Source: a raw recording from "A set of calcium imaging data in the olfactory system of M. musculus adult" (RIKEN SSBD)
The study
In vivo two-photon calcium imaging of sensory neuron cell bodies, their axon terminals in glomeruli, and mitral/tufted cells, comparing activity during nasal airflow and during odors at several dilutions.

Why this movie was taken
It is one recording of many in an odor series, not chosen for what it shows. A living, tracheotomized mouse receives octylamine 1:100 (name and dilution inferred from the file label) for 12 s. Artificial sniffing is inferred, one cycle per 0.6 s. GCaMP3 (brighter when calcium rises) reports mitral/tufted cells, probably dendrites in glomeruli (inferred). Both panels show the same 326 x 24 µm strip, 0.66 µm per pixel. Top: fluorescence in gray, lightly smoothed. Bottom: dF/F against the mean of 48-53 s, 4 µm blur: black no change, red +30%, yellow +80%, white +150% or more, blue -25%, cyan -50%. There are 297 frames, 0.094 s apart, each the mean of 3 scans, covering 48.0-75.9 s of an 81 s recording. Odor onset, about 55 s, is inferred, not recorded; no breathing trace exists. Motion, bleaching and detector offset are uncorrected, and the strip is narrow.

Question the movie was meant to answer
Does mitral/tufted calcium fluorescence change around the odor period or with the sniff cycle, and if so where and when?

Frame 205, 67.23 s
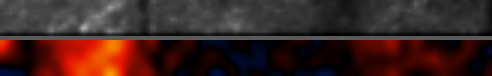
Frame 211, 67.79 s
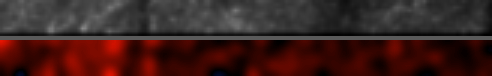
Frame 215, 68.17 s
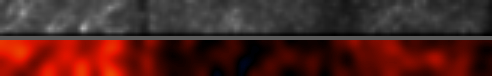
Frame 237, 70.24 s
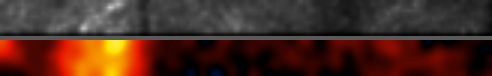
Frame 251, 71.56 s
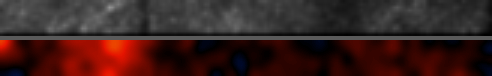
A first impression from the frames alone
Sniff-timed re-excitation grows after the middle territory's suppression has already ended. Frames: the inner half falls to about 12-15% near 67.9 s, then pulses up to about 80% at 69.4-70.1 s and fades by 75 s. The middle territory leaves suppression at 66.85-67.23 s and stays near or above baseline throughout this second response. The notes report the re-excitation in three repeats. Inference: suppression began slightly before the first responder's rise. If it simply tracked octylamine with a low threshold, lingering odor strong enough to re-drive the neighbour should also keep the middle territory low, and it does not. This asymmetry weakens plain residual odor. One candidate is receptor neurons leaving depolarization block or strong adaptation as concentration falls through an effective range, which would also explain the decline during odor. Others are a post-odor circuit rebound, or suppression that itself adapts or needs a higher concentration.

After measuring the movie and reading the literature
A smell response returns after the smell stops
In 4 of 4 trials in one mouse brain field, a patch of the first smell centre faded during a 12-second octylamine odor and, one to two seconds after the odor apparently ended, pulsed again with each sniff for about five seconds, although a neighbouring patch that the odor had dimmed had already recovered.

When a smell stops, the brain's response usually fades. Here one territory of the olfactory bulb, probably a glomerulus of mitral/tufted dendrites, answers twice. The decisive tests of why, an odor-detector trace, weaker dilutions and receptor-axon imaging, cannot be run on these files.

What is seen holds in 4 of 4 trials of one field. The inner half falls to +13 to +30% near 68 s and regrows to a sniff-averaged +79 to +108% at 69.6-70.2 s, near baseline by 75 s. The outer half has a smaller second rise in 4 of 4, and the right territory a slight one in 3 of 4.

The comparison with the middle is real. Its suppression lasts 11.9-12.1 s, matching the stated exposure, which I infer marks odor offset. At equal inner levels, the middle is higher after offset than in late odor by 0.09-0.16 in every pair tested, in 4 of 4 trials. So its suppression does not simply follow its neighbour.

Sniff timing adds a clue. Inner pulses come later through the odor and 13-25 degrees later still in the second response, 4 of 4. Simulated pulses of fixed timing, with the same envelope and frame averaging, do not reproduce this. Neither averaging three scans, projection to a strip, nor excerpting 48-76 s could plausibly create a five-second response; lateral motion, duplicates and saturation do not explain it either. Axial drift could affect the middle's slow later rise.

Several measurements go against my reading. The inner signal was already falling, and the fall speeds up at offset in only 2 of 4. The outer half shows no delay during odor, then jumps by 108-133 degrees in 4 of 4. The middle's late-odor suppression had nearly gone in 2 of 4. Escape from block should give a prompt rise, not a continued fall.

My best explanation, about 45%, is low residual odor re-driving a sensitive territory recovering from adaptation or partial block, while the middle needs stronger odor. The reader's asymmetry excludes strong residual odor, not a weak residue. An odor-delivery profile (23%) and circuit rebound (22%) remain open.

The nearest paper I opened, PMC13066794, reports mitral/tufted OFF responses opposite in pattern to ON responses. What remains, if the unavailable source paper does not plot it, is an already excited territory being excited again, with shifted sniff timing, while its neighbour's suppression is over. That is a new case of a known kind, counted in one field only.

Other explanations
1. Post-odor bulbar rebound or disinhibition without odor (22%). For: time-locked to offset in 4 of 4; M/T OFF responses are published, with released inhibition proposed. The outer half's phase jump also suits a new mode starting at offset. Against: inner timing continues from late odor; the rise starts after the middle has recovered.
2. Odor-delivery profile: second puff, leak, dead volume or desorption (23%). For: no odor trace; near-identical timing in 4 of 4; co-timed rise in the outer half 4 of 4 and slightly in the right territory 3 of 4. Against: the middle's suppression does not return, which argues against a second strong pulse only.
3. Airflow response sensitised after odor (8%). For: sniff-locked. Against: pre-odor amplitude 0.01-0.02, and timing differs by 92-119 degrees.
4. Motion, focus, light spread, averaging or scaling (2%). Against: see artefact tests; the middle pulses in a different phase and steps with the opposite sign.
The reader's argument: the asymmetry is real (4 of 4), but it excludes only residual odor strong enough to suppress the middle. The first sniff has the middle at -11% with inner at +25% (trial 22 only), but that sniff may already carry full odor.

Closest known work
Nearest opened: PMC13066794 (passages). Mouse M/T glomerular dendrites, 5 s odors, photoionization-checked; ON and OFF patterns anticorrelated, OFF activity after suppression, release of inhibition suggested. Same: post-offset M/T activity and the middle's release. Differs: here an already excited territory fades and is excited again, sniff-locked, under artificial sniffing. Left as new, if not in the source paper: that double response with a sniff-timing shift, in one field.
PMC6397952 (passages): M/T cells signalling concentration decrements. Differs: spike counts per sniff, concentration steps, no double response read.
PMC3578271 (passages): juxtaglomerular OFF cells. Differs: interneurons.
PMC5951802 (passages): glomerular responses decline slowly until odor offset, linked to reduced peripheral input. Same: decline. No second response in passages read.
PMC8059884 (passages): M/T suppression nearly always accompanied by reduced glutamate; bears on the middle.
PMC4585128, PMC8474650, PMC7335155, PMC6597857, PMC8275716 (keyword passages or no match): nothing matching found.
PMC3098702 could not be opened.

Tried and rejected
Earlier draft claim that the inner signal drops sharply at offset: narrowed, the fall accelerates in only 2 of 4. Earlier claim of odor-wide progressive delay: narrowed to the inner half; within it one window is not monotonic (trial 22: 147, 141, 162 degrees). Shared-frequency search gave inconsistent values, 1.62-1.71 Hz; replaced by aligning the middle's pre- and post-odor phase, which forces that average agreement. Pre-odor-only estimates 1.673 / 1.660 / 1.657 / 1.661 Hz agree within 0.002 Hz in 3 of 4; trial 21 differs by 0.013 Hz, so its pre-to-post phase differences are uncertain. At a fixed 0.6 s period the absolute differences change but the inner shifts stay positive. A check stopped after trial 21 and a check failed on code errors. One post-odor search was refused, quota used. A guessed paper id was not in the collection. Middle rebound above baseline not claimed: in trials 21 and 23 it keeps rising to 0.16-0.20 at 74-76 s, as drift would.

